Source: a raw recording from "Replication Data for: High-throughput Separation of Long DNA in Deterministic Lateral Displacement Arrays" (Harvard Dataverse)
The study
The authors pump purified, stained DNA of several lengths through PDMS micropillar arrays designed to sort by size, and vary pressure, DNA concentration and array design. There are no cells or enzymes; transport is passive.

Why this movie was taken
It is one of a series of recordings of T4 DNA (166 kbp) at low and high concentration and several pressures, made to measure where DNA lies across the channel. Here: 2.3 µg/mL, 5x TE with 3% beta-mercaptoethanol plus Pluronic, 1000 mbar, about 7.7 mm/s in the gaps, 22 °C. The view is the array outlet, with flow inferred bottom to top. Sample is fed in along one side, next to DNA-free buffer. Pillar pitch about 18 µm, gaps 2.8 µm, row shift 1/50. Grey is widefield fluorescence of YOYO-stained DNA; pillars are unstained. 10x, 1.6 µm/pixel; 220 consecutive frames, 101.7 ms apart (exposure 100 ms), 18.82 to 41.10 s of a 60 s recording. Flow start is unknown. Moving DNA is motion-blurred, apparent pattern motion can be aliased, and brightness cannot be compared between movies.

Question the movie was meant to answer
At this pressure and concentration, how is the DNA distributed across the outlet, and does that distribution change over time?

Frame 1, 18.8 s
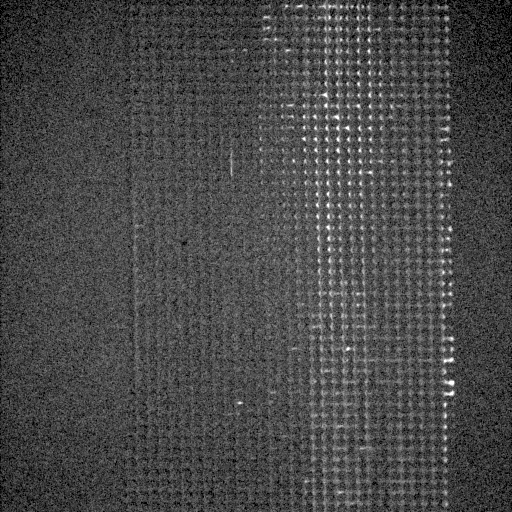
The system is purified T4 DNA, 166 kbp, pumped through a pillar array. At rest each molecule is a loose coil, probably 2 to 3 µm across and comparable to the 2.8 µm gaps. The usual rigid-sphere estimate gives this array a critical diameter near 0.6 µm, so relaxed coils should be bumped sideways along the tilted rows. At 7.7 mm/s, shear should stretch and deform them far faster than they relax, making their effective size uncertain. The experiment asks where the DNA exits and whether that position holds.

Flow is already established, and DNA occupies roughly half of the channel width. It is densest in a band several columns wide near mid-channel and in a narrow strip along one side wall, with weaker signal between; the opposite half is nearly empty. Going downstream, the columns lean away from the wall strip by one column in about 50 rows, so bumped DNA would be carried away from that wall. Which side received sample is not given, so the wall strip alone cannot show displacement. The band is brighter downstream, through slower DNA or only a change in focus.

The repeated spots lie between rows, where the channel opens and flow is slower than in the gaps, so DNA probably slows there on its way. A stationary-looking streak lies along the flow, about 40 µm long with a fainter 20 µm extension downstream, and may be tethered, stretched DNA. The brightest wall spots may be stuck DNA or places where passing DNA slows.

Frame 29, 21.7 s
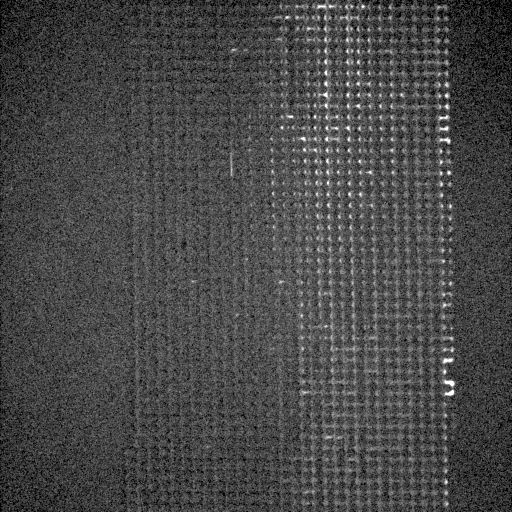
The outlet distribution held over these 3 s. The population in view has been replaced several times, so the mid-channel band and wall strip are continually rebuilt by new arrivals. DNA still fills about half the width, and the opposite half stays nearly empty.

Individual columns and short cross-row patches brighten and fade between frames. In the upstream half, a patch tends to follow DNA in the column on its sparse side and to precede DNA farther downstream in the next column toward the wall. Many patches are therefore probably molecules changing column. That step opposes the columns' lean and is the zigzag expected of undisplaced DNA.

At 19.6 s a run of spots followed one column on the sparse side for about a dozen rows, and at 19.7 s a fainter run continued from there for about 15 more. This was probably one molecule or small clump averaging about 2.5 mm/s, fast in gaps and slow between rows.

The long streak never moved, supporting tethered DNA. Beside the wall downstream, DNA lingered in one outer pocket until about 20.7 s and lay one row on by 20.9 s; rows nearer the outlet then brightened in turn, probably a clump held for about 2 s and then swept off. The brightest upstream wall sites flickered at fixed positions, so passing DNA explains them as well as stuck DNA.

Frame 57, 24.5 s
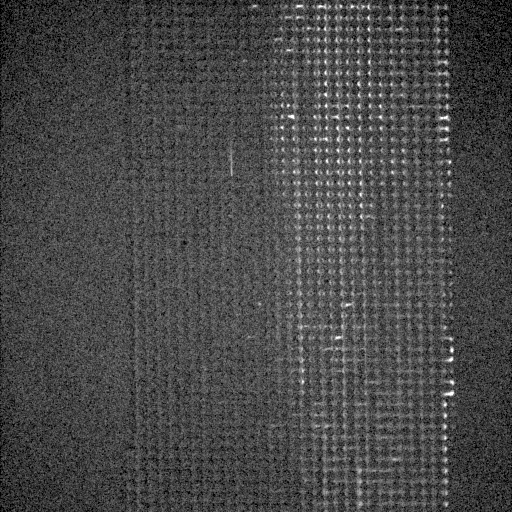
The DNA distribution is still steady: the mid-channel band, the weaker zone and the wall strip keep their places, and the opposite half stays nearly empty. What varies is the supply within the band. Bright runs of spots followed single columns for several rows upstream, in mid-band at 22.2 s and at the band's sparse edge at 23.1 s, and each was gone by the next view. These were probably single molecules or small clumps passing through, too brief to shift the band.

The wall sites follow the supply along the wall. DNA arriving there thinned from about 21.7 to 22.3 s, and this lull moved downstream. The five brightest sites nearly faded from 22.1 to 22.5 s and had refilled by 22.6 s, just after the supply returned. They are probably places where passing DNA slows, holding little of it for longer than a few tenths of a second.

The lone streak stays put at about 60 µm including its faint downstream third, near the 56 µm unstained contour length of T4 DNA. That fits tethered, almost fully stretched DNA. Its upstream 40 µm is about three times brighter per length than the rest, so more than one strand may lie there.

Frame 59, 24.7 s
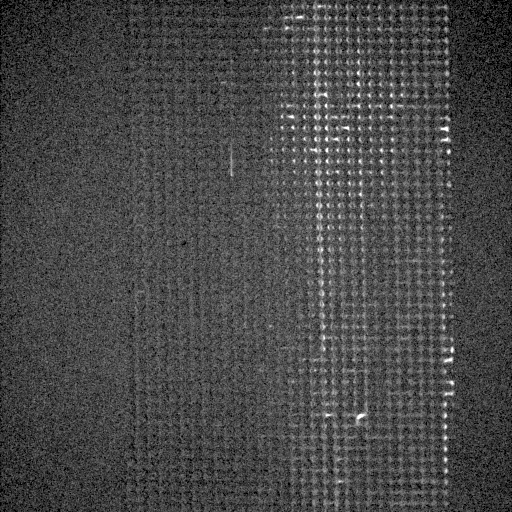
DNA is still passing through without shifting the outlet distribution, and a fast traverse can be followed. At 24.6 s a run of spots filled one mid-band column from the upstream edge over about 17 rows. By 24.7 s a run in the same column began near where the first ended and continued for about 30 rows, to the outlet end of the view, with no run left behind. If this was one molecule or clump, it covered roughly 0.5 mm in one exposure, near 5 mm/s. That is below gap speed, as expected if it slows between rows, and supports the inferred flow direction.

The track follows the column's slight lean toward the sparse side, which fits bumping away from the wall strip. It does not prove it, since an undisplaced molecule need change column only once per 50 rows.

Nearby, a second bright body entered over a few rows, then advanced at most about one row by 24.7 s, when it was stretched across the flow toward the wall. It was probably a clump or molecule briefly caught on a pillar, or crossing into the next column. Wall DNA persists at the same sites.

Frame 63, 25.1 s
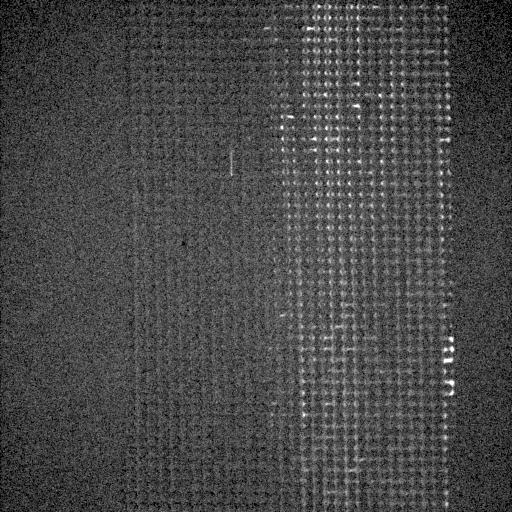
The outlet distribution is unchanged, and a second traverse repeats the one seen at 24.6 s. At 25.0 s a run of spots filled one column near the band's sparse edge, from the upstream boundary over about eight rows. By 25.1 s a run in that column began where the first ended and continued about 14 rows downstream. One molecule or clump probably covered roughly 250 µm in an exposure, about 2.5 mm/s, again below gap speed. It too stayed with the leaning column, which is still compatible with bumping but too short to prove it.

The body caught in mid-band at 24.7 s was gone by 24.8 s, so that hold was brief. At the band's sparse edge farther downstream, one site was bright at 24.7 and 24.8 s, dark at 24.9 s and bright again at 25.0 s. Successive passing molecules fit that flicker at least as well as one held there.

The wall sites changed independently: the downstream sites weakened while the upstream ones stayed and brightened. The two groups are some 20 rows apart and see different stretches of arriving DNA, so this does not separate local capture from uneven supply.

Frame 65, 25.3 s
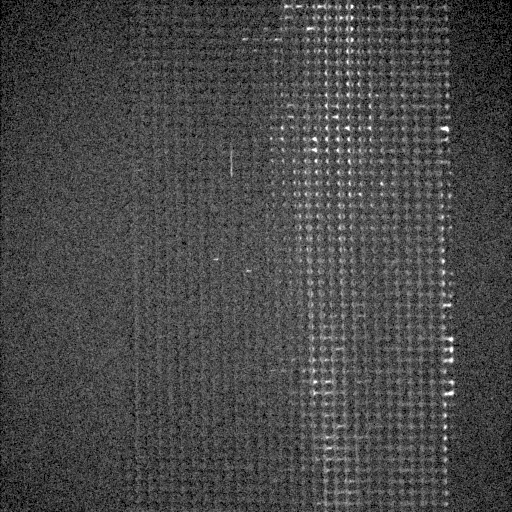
The outlet distribution is unchanged, but a few molecules also leave through the nearly empty half. At 25.3 s two isolated spots appeared there, each in a single row and elongated across the flow, with no run behind them. Free DNA should leave a run, so these were probably molecules briefly held between rows, or passing ones whose fast stretches were too faint to see. They are too few to widen the band.

In mid-band, a run of about eight rows entered one column upstream at 25.2 s. Brighter spots lay farther along that column at 25.3 s, possibly a third traverse, though less distinct than the earlier two.

Beside the wall, the brightest downstream DNA shifted between neighbouring rows from one exposure to the next. DNA creeping one row in 0.2 s could explain that, but a site's brightness says almost nothing about the same site an exposure later, so newly arriving molecules fit better. The band-edge site flickered too, dark at 25.3 s after being bright at 25.2 s, as expected of successive passages.

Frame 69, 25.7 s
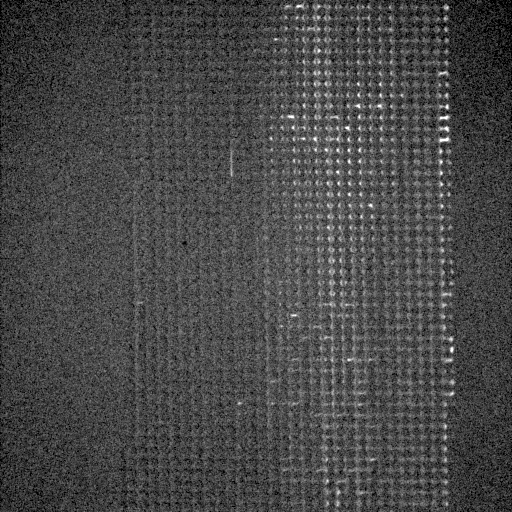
DNA kept arriving as separate bodies while the outlet distribution held. At 25.5 s two neighbouring mid-band columns lit up together from the upstream boundary, one over about ten rows and the other over fewer. By 25.6 s both runs lay farther downstream, with the less advanced column still lagging. This was probably two molecules, or a loose clump split by a pillar, since one coil should not fill two columns for long. Uneven supply can therefore reach adjacent lanes at once without shifting the band.

The two molecules in the sparse half were nearly gone by 25.4 s, so any hold there lasted about one exposure.

Along the wall, DNA downstream spread from one main row to several from 25.5 s, whereas the upstream sites stayed bright until 25.6 s and weakened sharply by 25.7 s. Arriving wall DNA had already dropped at 25.6 s, one exposure before, so that fading probably reflects a brief gap in supply rather than release of stored DNA. The streak has not moved.

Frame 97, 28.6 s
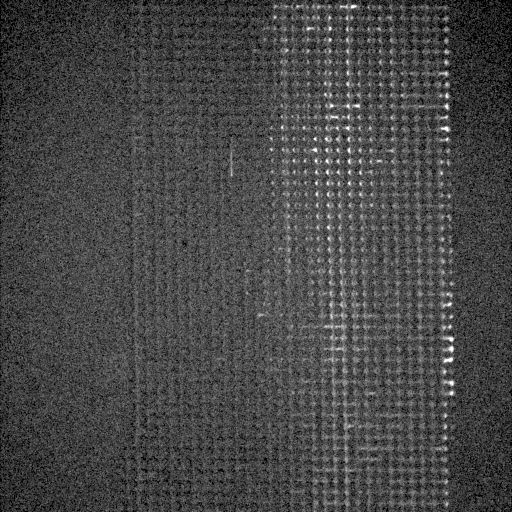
The outlet distribution held for another 3 s: DNA still exits in the mid-channel band and the wall strip, and the opposite half carries only scattered spots that are gone by the next view. Within the band, cross-flow patches recur at fixed places. One site on its sparse edge flickered throughout, each brightening lasting only one or two exposures, and others did so within a few rows. DNA therefore passes or slows there repeatedly but is not held for long. In the upstream half, patches still tend to have DNA upstream in the sparse-side column just before and downstream in the next column toward the wall just after, which fits molecules stepping between columns.

Along the wall, the upstream sites regained their brightness by 26.2 s, dimmed around 27.6 to 27.7 s, then recovered, while those downstream faded unevenly to mainly one site. The dimming came about 0.2 s after DNA arriving along the wall had thinned, so supply still explains it best.

The streak keeps the same length and its upstream end stays fixed, as expected of tethered DNA pulled taut.

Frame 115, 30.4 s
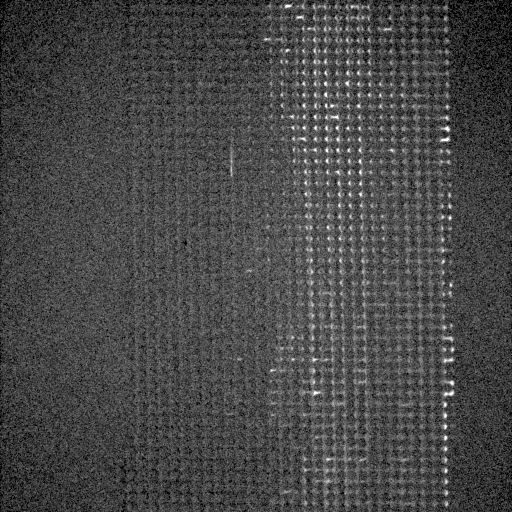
The outlet distribution held for nearly another 2 s, though the mid-channel band's sparse edge is less sharp than "held" implies. It is carried by so few molecules that its apparent position shifts by a column or two between exposures, upstream and downstream independently. This is probably chance arrival of separate molecules rather than lasting displacement. A downstream site on that edge was bright from 29.2 to 29.4 s and again at 29.6 s, then dark past 30.1 s, which fits brief slowing or successive arrivals.

Along the wall, the upstream sites dimmed at about 30.2 s, with the most downstream of them faintest, after arriving DNA had thinned at 30.0 to 30.1 s. Some of the DNA there joins adjacent rows on the wall side, probably passing through slow flow around the last pillars.

The streak is unchanged, about 60 µm counting its faint downstream part, with its upstream end fixed. That slightly exceeds T4's 56 µm unstained contour, which YOYO can lengthen by up to about 36% at saturation (PMC3799460), so stretched T4 DNA remains plausible. The brighter upstream part may still hold more than one strand.

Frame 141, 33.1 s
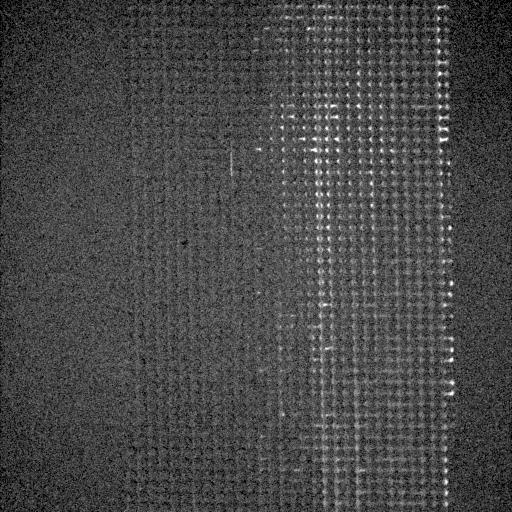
The outlet distribution held, but DNA loads its lanes unevenly. By 33.1 s two adjacent mid-band columns carry a long, bright run from upstream to a group of cross-flow patches, and beyond those the band is dimmer. Patches kept appearing in these few rows throughout, in changing columns, each lasting about one exposure. DNA is therefore probably slowed there again and again without being stored. The step in brightness could mean slower passage at those rows, or simply that one or two molecules have not yet travelled farther, since at about 2.5 mm/s DNA crosses the view in a few tenths of a second.

Along the wall, DNA spread over more downstream rows from 32.1 s, reaching the outlet end of the view. The upstream sites stayed bright through 32.8 s and weakened by 33.0 s, one exposure after the DNA arriving along the wall had begun to fall, again as expected if supply sets their brightness.

The tethered streak has kept its length and its fixed upstream end throughout, so nothing suggests unravelling.

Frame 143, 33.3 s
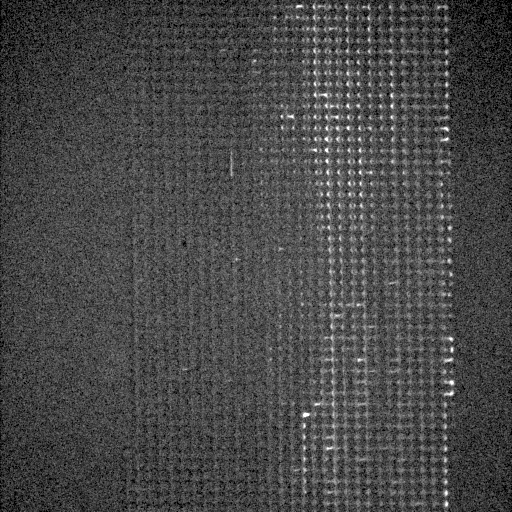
Newly arriving molecules refilled the mid-channel lanes without shifting the outlet distribution. The dimmer stretch beyond the cross-flow patches brightened by 33.2 s, when one lane shone through to the outlet end, and by 33.3 s several neighbouring lanes were bright there. The gap thus filled within an exposure or two, which argues against lasting retention at the patches.

At 33.3 s a new run of spots filled one column at the band's upstream sparse edge for about eight rows. It ended in a bright body stretched across the flow, with another spot one row on and one column toward the wall. One molecule or clump was probably crossing between rows into the next column. That step opposes the columns' lean and is the zigzag expected of undisplaced molecules; upstream patches in this movie have tended to be followed by DNA in that next column, though hooking on a pillar could look the same in a single frame.

Along the wall, the upstream sites had been weak from 33.0 to 33.2 s and were recovering by 33.3 s, while the downstream run largely cleared. The tethered streak held.

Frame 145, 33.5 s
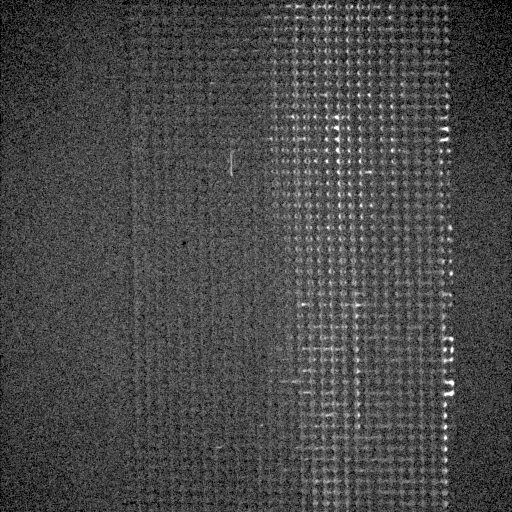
DNA near the band's sparse edge moved downstream mainly as one strong run. At 33.4 s it filled an edge column over about 20 rows upstream, and by 33.5 s the same column was bright over about 17 rows farther down. This was probably one molecule or clump. With one or two fainter runs beyond it, it made the edge look wider for a frame, but neighbouring lanes did not rise together, so this was not a broad packet and the outlet distribution has not changed.

One mid-band column gave another traverse: a run entering upstream at 33.4 s was continued by about 11 rows at 33.5 s, roughly 2 mm/s. The body stretched across the flow at 33.3 s was gone by 33.4 s, so its crossing or hold lasted about one exposure.

In the sparse half, one molecule stayed at its site through 33.4 s, so holds there can outlast a single exposure. Upstream wall sites brightened, just after more DNA arrived along the wall. The streak's faint downstream end curves slightly, as it has from the start, which fits a free end.

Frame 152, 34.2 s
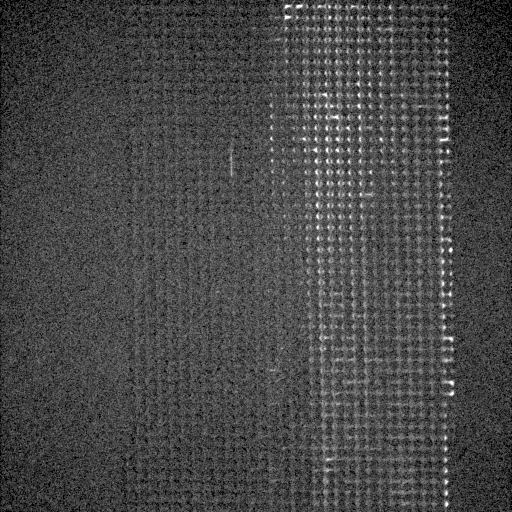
The band's sparse edge thinned by chance, and the outlet distribution has still not shifted lastingly. By 34.2 s few molecules occupied the edge columns anywhere along the view. One column there, separated from the main band, still carried a run of about eight rows, probably a molecule or clump passing outside the band.

Short cross-flow patches recurred in the same few rows downstream from 33.6 to 34.1 s, then largely cleared. DNA was probably slowed there repeatedly. A line of patches stepping toward the sparse side need not be one molecule moving that way, since several molecules in neighbouring lanes could produce it.

Along the wall, the upstream sites dimmed at 33.8 to 33.9 s, were bright at 34.1 s and dimmed again at 34.2 s, so they keep no store of DNA for long. The outer pockets farther downstream behave differently: a bright clump there has crept about two to three rows along the wall since 33.6 s, of order 0.1 mm/s, some twenty times slower than DNA in the band. It is probably DNA caught in slow flow behind the last pillars. The tethered streak held.

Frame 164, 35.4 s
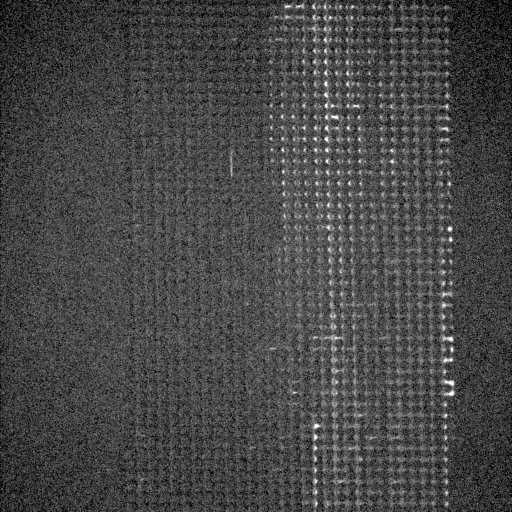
DNA still exits in the mid-channel band and the wall strip. By 35.4 s the lanes in the band's core had dimmed, leaving one lane strongest. Lanes brighten and dim independently of their neighbours, so this is probably a chance lull between separate molecules rather than a shared packet.

Two bodies entered separately in neighbouring mid-band columns, one at 35.2 s with a run of about 11 rows and another at 35.4 s with about eight. Each run ended downstream in a brighter body, so each molecule or clump probably slowed or was caught there late in the exposure.

Faint, short runs appeared near the opposite wall at 34.6, 35.0 and 35.2 s, so a little DNA probably travels there too; its origin is unclear.

Upstream wall sites stayed bright. Downstream of them, the clump in the outer wall pockets slowed, advancing only about one row between 34.5 and 35.4 s and brightening as it sat there. DNA is thus retained for a second or so in these pockets, unlike at the flickering upstream sites. The tethered streak held.

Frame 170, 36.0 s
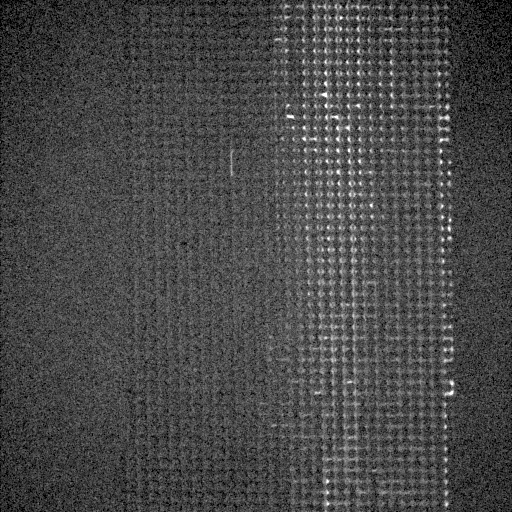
DNA reloaded the band's core, and the outlet distribution has still not shifted lastingly. By 36.0 s several core lanes are bright in mid-view, more than at 35.4 s, while the sparse edge is close to its usual level.

The body entering at 35.4 s gave the longest traverse yet. A run of about 16 rows took over near its position at 35.5 s, and at 35.6 s another began near that run's downstream end, one column nearer the wall strip. This is probably one molecule or clump averaging 2 to 3 mm/s that changed column on the way. That step opposes the lean of the columns, as expected of an undisplaced molecule and not of a bumped one. Another body entered one column nearer the wall at 35.5 s, so a second molecule could look similar.

Upstream wall sites weakened from 35.9 s, just after arriving wall DNA thinned at 35.8 s. The clump in the outer pockets farther downstream moved on by about one row, too far away and too early to have been fed by that fading. The tethered streak held.

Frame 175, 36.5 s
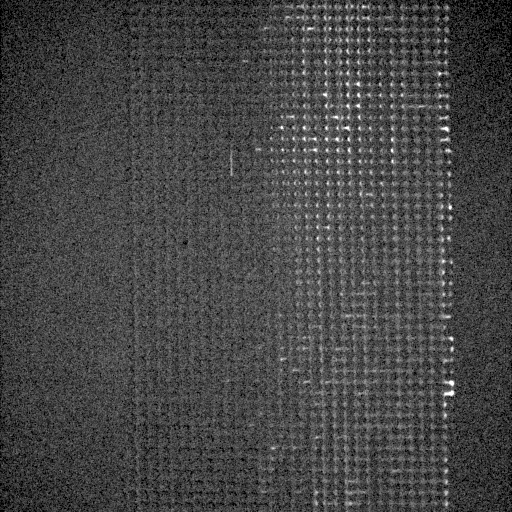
The outlet distribution still has not shifted lastingly, but DNA passed through the mid-channel lanes as separate bodies and the core then dimmed. One body's run filled a core column upstream at 36.1 s, and by 36.2 s that column was bright farther downstream. A second followed one column toward the sparse side at 36.2 s, and its run continued at 36.3 s roughly where it had begun, giving just over 2 mm/s. Another entered a few columns toward the wall at 36.3 s and had a fainter continuation at 36.4 s. Each was probably a molecule or small clump.

By 36.5 s the upstream and middle core lanes had dimmed almost to the level of the zone beside the wall. No shared packet is needed to explain this; a chance gap between independently arriving molecules would do.

Along the wall, the upstream sites, including the most upstream pair, faded sharply at 36.4 s and the pair was bright again at 36.5 s, following a dip in arriving DNA at 36.3 s. The clump in the outer pockets moved on by another two rows or so. The tethered streak held.

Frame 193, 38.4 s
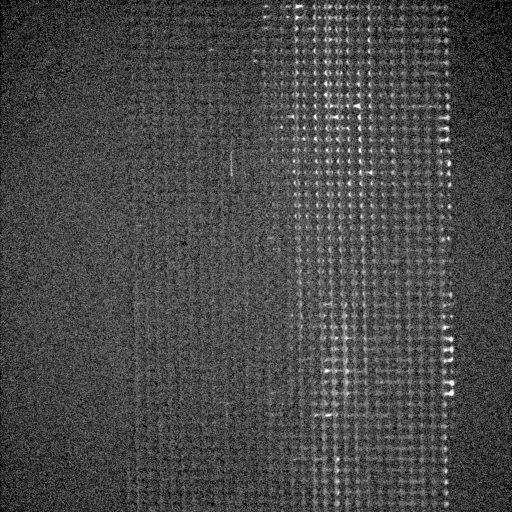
The outlet distribution still has not shifted lastingly, and the lean supply seen at 36.5 s has ended. DNA reloaded the band's core upstream: one lane was conspicuously bright there by 38.0 s, and by 38.4 s two nearby lanes were.

One lane beyond the band's sparse edge carried a run of about 11 rows at 37.1 s and a shorter one at 37.7 s, with little between. These were probably separate molecules or clumps. Cross-flow patches recurred in one upstream row from 37.4 to 38.0 s, probably as successive molecules slowed or changed column there.

Along the wall, arriving DNA thinned from 36.8 to 37.0 s. The most upstream pair of sites faded from 36.9 s and the rest of that group by 37.1 to 37.2 s, and the pair had recovered by 37.4 s. The lull thus travelled downstream, which supports supply rather than local release.

The clump in the outer wall pockets kept creeping: since 33.6 s it has moved about ten rows, roughly 35 µm/s, pausing for up to about a second at a row. Several clumps relaying could look similar. The tethered streak held.

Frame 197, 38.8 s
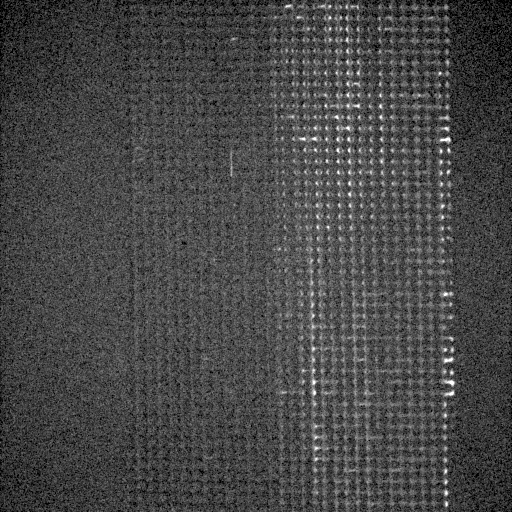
The outlet distribution still has not shifted lastingly; the band's sparse edge stays near its usual place while individual molecules pass.

One lane near that edge gave another traverse. A run of spots filled about nine rows from the upstream boundary at 38.7 s; at 38.8 s a run in the same column began near where it had ended and continued for about 12 rows, just over 2 mm/s. This was probably one molecule or small clump that stayed with its leaning column. A shorter run a few rows behind was probably a second molecule, or a piece left trailing.

Along the wall, the clump that crept through the outer pockets had reached the row just upstream of the bright downstream group by about 38.4 s, and that group brightened from 38.8 s. Its DNA is probably now being delivered there. The upstream sites only flickered, as their supply did, and the tethered streak held.

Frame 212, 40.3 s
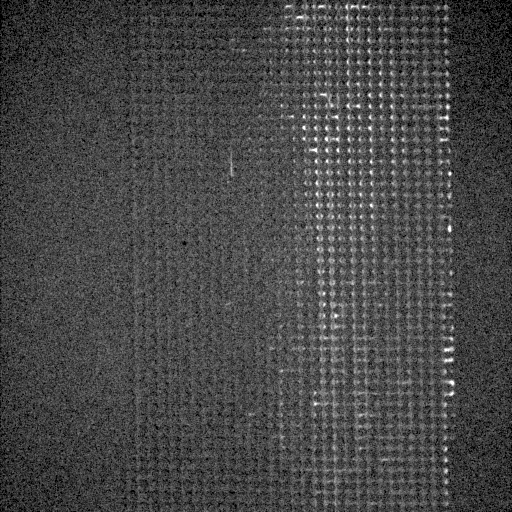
The outlet distribution still has not shifted lastingly: DNA keeps to the mid-channel band and wall strip as single molecules come and go. The traverse seen at 38.8 s was gone by 39.0 s. By 40.3 s two adjacent core lanes were loaded into mid-view, while few molecules occupied the sparse edge there.

At 39.3 s several short cross-flow patches lay on a diagonal, about one column toward the sparse side for every two rows downstream. That is far steeper than the 1/50 row shift, so bumping alone cannot explain it. One exposure later another line of patches sloped the opposite way, so these were probably several molecules in neighbouring lanes, each slowing or crossing between rows. An isolated spot in the sparse half at 40.0 s had nearly vanished by 40.3 s.

At the wall, rows between the downstream group and the outlet brightened in turn from about 38.9 to 39.5 s, probably the clump from the outer pockets being swept off once it left them. The most upstream pair dimmed at 39.8 s for about one exposure, again too brief for lasting capture. The tethered streak held.

